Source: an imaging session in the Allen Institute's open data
# Somatostatin cells in visual cortex answer more strongly as the pupil widens

A mouse sits motionless while the same photograph flashes at it again and again. Every so often its pupil widens by a few percent. As each widening begins, nine somatostatin (Sst) interneurons in its primary visual cortex answer the photograph about 1.7 times as strongly as when the pupil is narrowing. When the mouse walks, their responses double. On a grey screen the same changes in arousal do almost nothing to their calcium signal.

In the best-known account of cortical arousal, Sst cells are the ones that get switched off. Here, as in some earlier studies of running, arousal instead amplified what vision gave them. Effort mattered less: when the mouse gave up working two thirds of the way through, their average response stayed the same.

## The cells and the experiment

Other work has shown that Sst cells inhibit the dendrites of pyramidal neurons. They gather excitation from many nearby pyramidal cells, prefer large stimuli, and help a large pattern suppress the response to its centre (Adesnik et al., 2012). They are in turn inhibited by interneurons that express vasoactive intestinal peptide (VIP). Arousal excites VIP cells, which should quiet Sst cells and release the pyramidal cells. An Sst cell therefore stands between two opposing effects of arousal: more inhibition from VIP cells, and more excitation from its pyramidal neighbours.

This session, from the Allen Institute's Visual Behavior project, followed nine Sst cells 275 µm deep, in about lower layer 2/3, in a five-month-old male mouse. The cells carried the calcium indicator GCaMP6f and were imaged 31 times a second. Activity is given as percent brightening, which a large constant background in the images understates, most of all in dim cells. Ranges in brackets are 95% confidence intervals within this one session.

For an hour, one of eight natural pictures flashed for 250 ms every 750 ms. The mouse earned water by licking when the picture changed, and about one flash in 24 was left out. The pictures were familiar from ten earlier sessions, but omissions had appeared in only one. Five minutes of grey screen came before and after the task, followed by ten showings of a 30-second film.

The mouse was a modest performer. It caught 55 of 129 changes in the first 39 minutes, then all but stopped licking and caught none of the remaining 125. It walked during only 14% of flashes, slowly, at about 4 cm/s. This left long stretches in which arousal varied without walking or licking.

## 1. Without a picture, the cells almost never burst

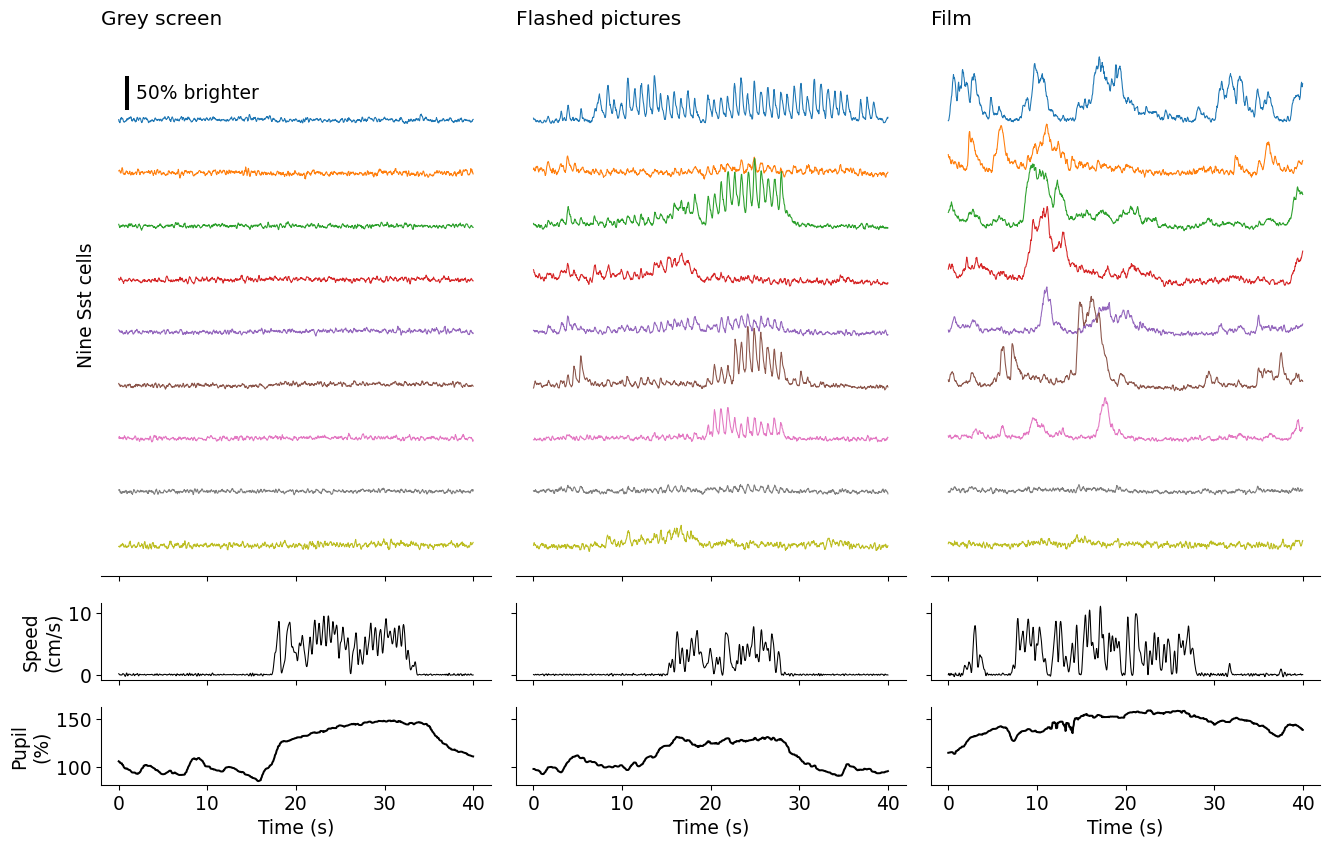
The figure shows the nine cells during 40 seconds each of grey screen, task and film, with a bout of walking in each. In nearly ten minutes of grey screen, seven cells produced no detectable calcium event. One produced a single event, and one produced ten. The average was 0.13 events per cell per minute, against 5.4 during the task and 23 during the film.

Shared activity also depended on vision. During the task, when one cell answered a picture more strongly than usual, the others tended to do so too. In the still mouse, the average correlation between pairs was 0.24. The same measure was 0.02 during omitted flashes and about zero on the grey screen. No spontaneous pattern resembling the evoked one could be seen, although so little activity leaves little to compare.

Calcium events mostly reflect bursts, and even a flashed picture produced one only 7% of the time, so slow, steady firing could have gone unseen. The likely reason for the quiet is that excitatory synapses onto Sst cells are known to start weak and strengthen with repeated use. Scattered pyramidal spikes on a blank screen would then seldom drive a burst.

## 2. Strong responses come just before the pupil dilates

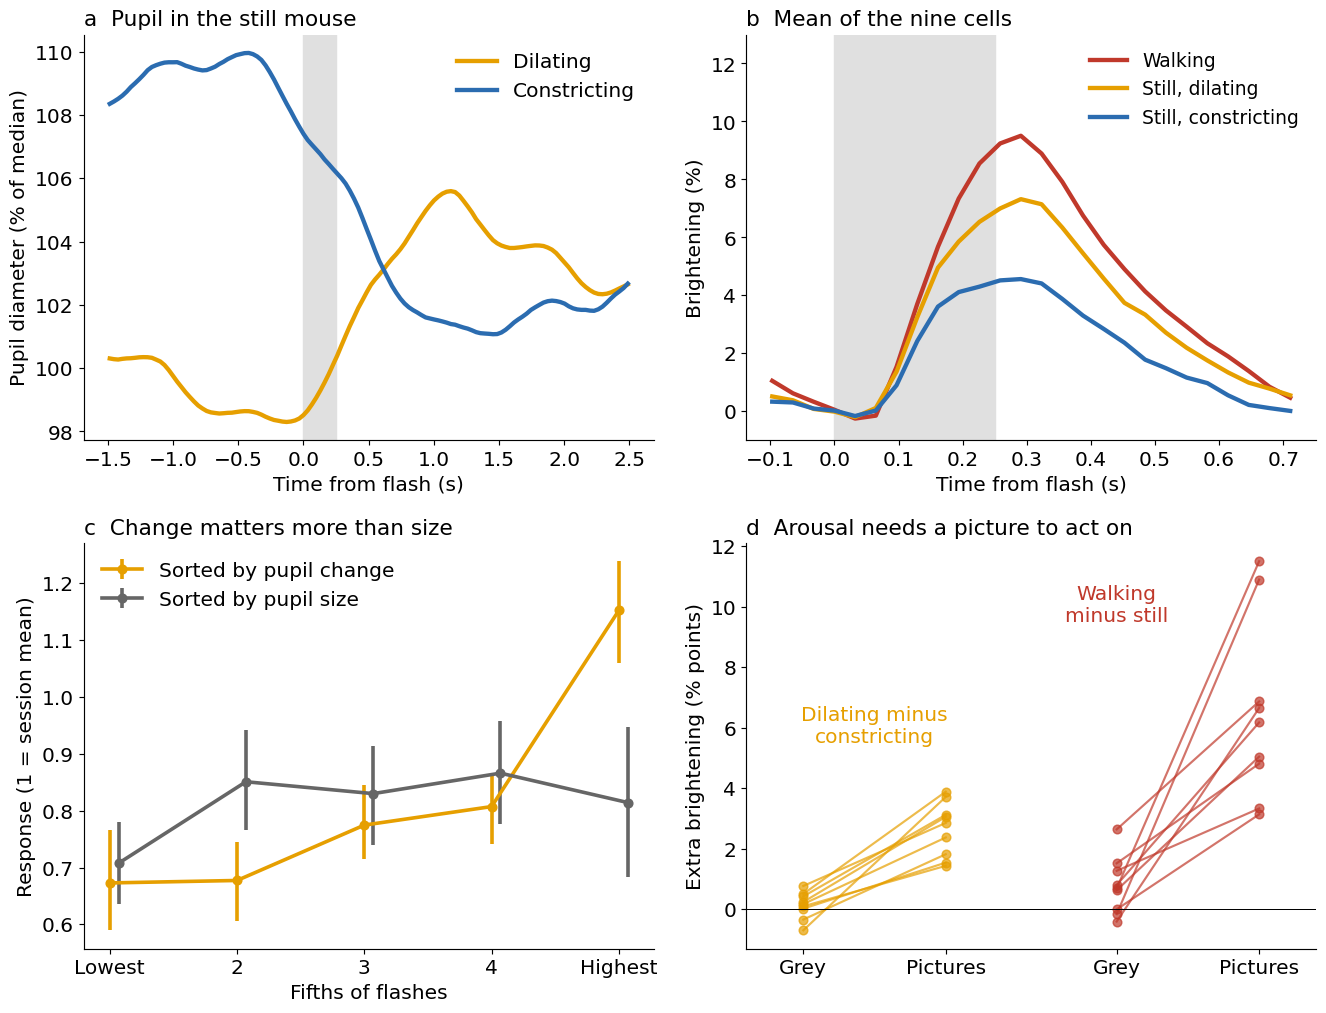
The clearest view of arousal comes from 1,709 repeated flashes during which the mouse neither walked nor licked. In the top fifth of these, ranked by pupil change, the pupil widened by about 5% between that flash and the next. In the bottom fifth it narrowed by about 5% (panel a). For the same pictures, Sst responses were 1.71 times larger during dilation (1.52–1.94; panel b). The increase was significant in each of the nine cells and ranged from 1.3-fold to 2.8-fold. Most of it came with the fastest dilations.

Pupil size at the time of the flash mattered much less (panel c). The widest fifth of pupils were 36% wider than the narrowest, yet responses differed by a factor of only 1.15 (0.94–1.38). Two cells did follow size. Extra light entering the eye cannot explain the dilation effect, because dilating pupils were on average the smaller ones when the flash arrived.

The cells ran ahead of the pupil. Response size correlated best with the speed of dilation 0.55 seconds after flash onset, about a quarter of a second after the calcium peak. That correlation was 0.28, whereas mismatching the two records in time never gave more than 0.08. Pupil change just before the flash predicted almost nothing.

The ratio stayed between 1.4 and 1.8 when the brain image was steadiest, when the eye moved least, when the mouse was still for five seconds either side, and after it had quit the task. The surrounding haze of labelled fibres showed the same effect, but subtracting it in full left the cells' ratio at 1.7.

In other work, noradrenaline axons in cortex track the rate of dilation, while acetylcholine axons better track a sustained wide pupil (Reimer et al., 2016). The Sst responses here resemble the noradrenaline pattern. A reasonable guess is that one brief burst of arousal reaches both the visual pathway and the slower iris, although a strong visual response could instead help trigger the dilation. No transmitter was measured, and small movements of the face or body could be part of the same event.

## 3. Walking doubles the response, but needs a picture to act on

Responses during walking were 2.0 times those during stillness (1.8–2.2). Eight cells gained between 1.9-fold and 2.9-fold, and the ninth gained 1.3-fold. Walking did more than dilate the pupil: it still doubled responses when only flashes with a narrowing pupil were compared.

Arousal scaled the responses and largely preserved preferences. Seven of nine cells kept the same best picture whether the mouse walked or sat. Picture identity alone predicted 28% of the variation in responses to held-out flashes. Adding behaviour and stimulus history as fixed offsets raised this to 37%, and letting them scale each picture's response raised it to 44%. Some of this scaling could come from the indicator, which favours bursts over single spikes.

With no picture, there was little to scale (panel d above). Walking added 6.5 percentage points of brightening during flashes and 0.8 on the grey screen. Dilation added 2.6 points and 0.1. Walking also brought out no response when a flash was omitted. Movement of the brain under the microscope would not be so selective.

Sst cells are known to hyperpolarize during dilation in front of a blank screen (Reimer et al., 2014), a change that calcium imaging would miss in cells already quiet. Running is known to increase their activity during visual stimulation, while in darkness it does little or slightly lowers it (Pakan et al., 2016; Dipoppa et al., 2018). This session agrees about visual stimulation, and extends the effect to small dilations in a still animal. It differs in one respect: both studies found a grey screen sufficient for a clear running effect. The slow pace of this mouse, or weak activity going unseen, may account for that.

The probable mechanism is that arousal raises the visual responses of pyramidal cells, and their extra excitation outweighs any extra inhibition from VIP cells. On this reading, dendritic inhibition grows in step with the activity it has to restrain.

## 4. Each cell has its own preferences, in pictures and in film

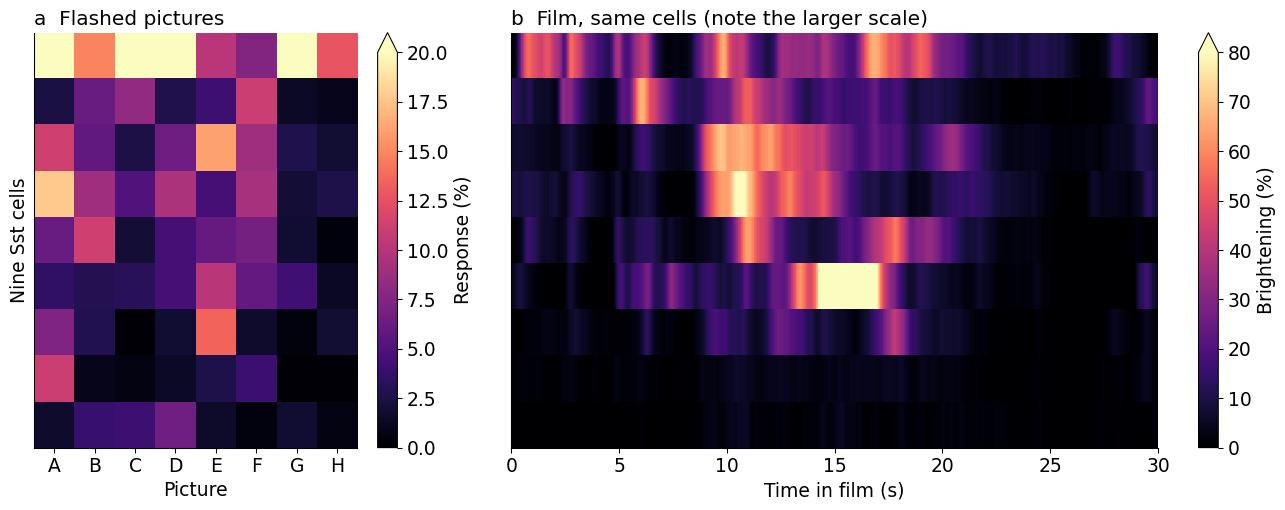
The shared gain acted on quite different cells, shown here in the same order as in the first figure. All nine responded to the flashes and distinguished among the pictures (panel a). A typical cell answered most pictures a little, but only three at more than half its best response. Best responses ranged from 7% to 34%, and six different pictures were some cell's favourite.

These nine inhibitory cells were enough to identify the picture on 65% of held-out single flashes, where chance is 12.5%. Accuracy was 80% during dilation and 56% during constriction. Some of that improvement may simply reflect larger signals rising above imaging noise.

The cells reached a fifth of their peak 78 to 106 ms after flash onset, and half of it at 104 to 149 ms. Three cells consistently reached the first mark about 20 ms ahead of the five slowest. About a third of that lead comes from the order in which the microscope scans the cells, and calcium handling, as well as wiring, could produce the rest.

The film drove seven cells far harder than the flashes did (panel b). Their average peaks reached 42% to 138%, a median of 3.8 times the peak for their best picture, and one cell reached 14 times. Their time courses were repeatable, with correlations of 0.57 to 0.81 between showings, and mostly distinct, although two cells were nearly identical. The pupil was about a third wider than in the task, but peaks were also large in the first two showings, before it had widened much or the mouse had walked. The two remaining cells reached only about 6%.

The group shared a broad envelope too. It averaged 24% between seconds 8 and 20 of the film and 3% in the last eight seconds. Sst inhibition in this patch of cortex probably varies greatly with the scene.

Continuous input should suit strengthening synapses, although it also lets calcium accumulate, so these ratios are not firing-rate ratios. The distinct preferences suggest that each cell samples a biased set of pyramidal cells, or a slightly different part of the visual field.

One cell stood apart throughout. It had the largest flash responses, gained least from walking and from dilation, and produced ten of the eleven grey-screen events. It might belong to a different subtype, but one cell cannot establish that.

## 5. A changed picture mainly strengthens the late response

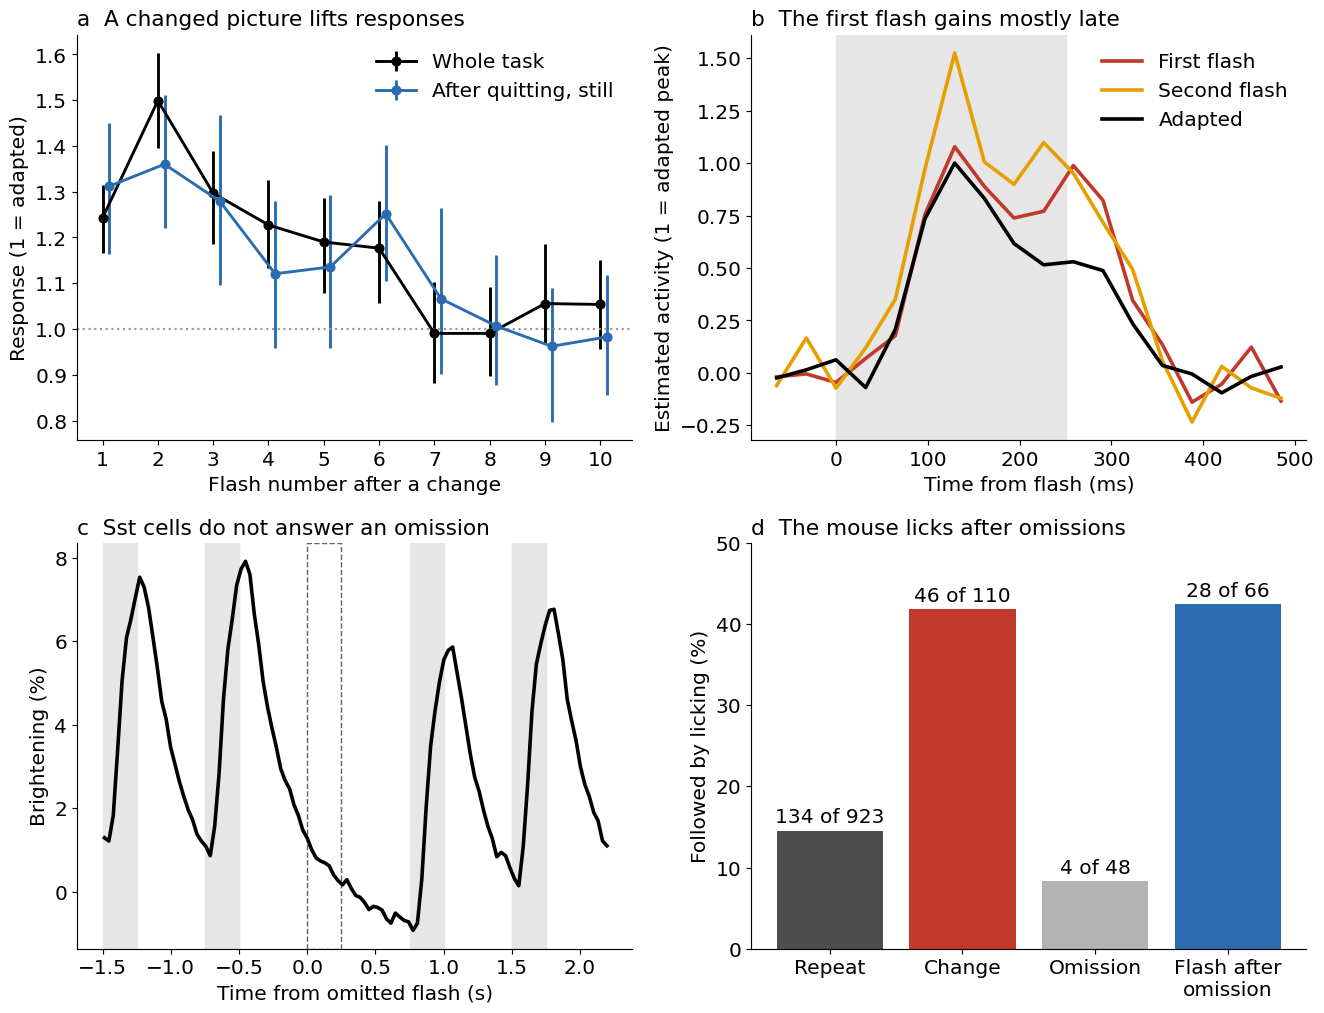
The first flash of a changed picture evoked 1.25 times the adapted response, meaning the response from the seventh flash onward (1.15–1.35). The second flash evoked still more, 1.50 times (1.39–1.61). Responses then settled by the seventh flash, 4.5 seconds after the change (panel a).

The first flash gained unevenly in time (panel b, with the indicator's slow decay removed). Early activity, from 65 to 160 ms, averaged 1.03 times the adapted level. Late activity, from 195 to 325 ms, was 1.54 times as large (1.35–1.75). An adapted picture produced an opening burst that fell to about half, while a fresh picture kept the cells going. Arousal also favoured the late phase: dilation raised early activity 1.4-fold and late activity 2.2-fold.

These averages hide a carry-over from the old picture. The same new picture evoked 1.50 times the adapted response if it replaced one of a cell's four best pictures, but only 1.02 times if it replaced one of the four worst. The flat early average was thus a mixture of a rise, to 1.28, and a fall, to 0.84. Late activity rose in both cases, 1.9-fold and 1.4-fold. Recent activity seems to prime the next response, through strengthened synapses or simply through leftover calcium making the indicator more sensitive.

The change response needed no reward or action. After the mouse had quit, and while it sat still, the first flash still evoked 1.31 times the adapted response. The second flash was then only 1.04 times the first (0.92–1.17). Yet its extra peak did not require the mouse to catch the change. While the mouse worked, the second flash was about 1.3 times the first after hits and misses alike, although only hits widened the pupil. Priming by the first flash may explain part of that peak.

A plausible mechanism for the late gain is that the opening burst reflects the first wave of visual input, relayed by local pyramidal cells, while the late phase reflects their sustained firing. A fresh picture recruits unadapted pyramidal cells, which fire for longer. If so, most of the extra Sst inhibition arrives after that first wave has passed.

## 6. The mouse reacts to omissions, and the Sst cells do not

Across 201 omitted flashes, no cell gave a response at the expected time. Fluorescence simply kept falling until the next real picture (panel c).

The mouse did notice the gap (panel d). While it was working, and had not licked for a few seconds, it licked after 15% of ordinary repeats and 42% of true changes. It seldom licked during an omission. But it licked after 42% of the flashes that followed an omission, although these always showed the same picture as before and were never rewarded.

The Sst cells did not make this mistake. Over the same working period, their response to the flash after an omission was 1.01 times the adapted response (0.84–1.19), with no late gain. Their response to a true change was 1.28 times (1.18–1.39). Two events that provoked licking equally often were treated differently by these cells.

Their adaptation therefore appears specific to the picture and survives a 1.25-second gap. VIP cells in this task are known to ramp up through omissions of familiar pictures (Garrett et al., 2020). One guess is that their inhibition, or the loss of priming, cancels whatever recovery the pause allows. Another is that recovery simply takes longer. Either way, the mouse's false alarms seem to draw on a signal that these Sst cells do not carry.

## 7. The cells do not foretell a false lick or mark the end of effort

On 85 ordinary repeats, the still mouse licked in error, at least 400 ms after flash onset. The Sst response before those licks was 1.01 times the response on comparable flashes with no lick (0.83–1.21). Only the next flash, arriving after licking had begun, was enhanced, by a factor of 1.25 (1.07–1.44).

True changes were less clear-cut. In the first 290 ms, responses on hits were 1.09 times those on misses (0.93–1.31). Extending the window to 400 ms, still ahead of the typical lick at 510 ms, gave 1.19 (1.03–1.36). A small decision-related signal is possible, but the arousal that accompanies acting would explain this late difference equally well.

Quitting the task left no mark on the average response. With the mouse still and not licking, responses in the last 19 minutes of work were 0.98 times those in the 21 minutes afterwards (0.84–1.13). They had grown earlier, 1.37-fold from the first 20 minutes of work to the last 19 (1.19–1.60), perhaps through a slow change of state or drifting focus. The mouse does not seem to have become drowsy, since its pupil was 12% wider after quitting than while working. It may just have had enough water.

## What this suggests about the circuit

In this mouse, three things accounted for much of what an Sst cell did: what was on the screen, what had been shown just before, and whether arousal was rising or the animal was walking. All three are things that should also set the activity of nearby pyramidal cells. The simplest interpretation is that these Sst cells return inhibition in proportion to sustained local excitation, each weighted toward its own preferred scenes.

That interpretation rests on nine active cells in one animal, with no pyramidal or VIP cells recorded. It makes a testable prediction. If the arousal gain is inherited from pyramidal cells, holding their visual responses constant should remove the Sst increase during dilation, and might uncover the suppression that the VIP circuit is expected to produce.

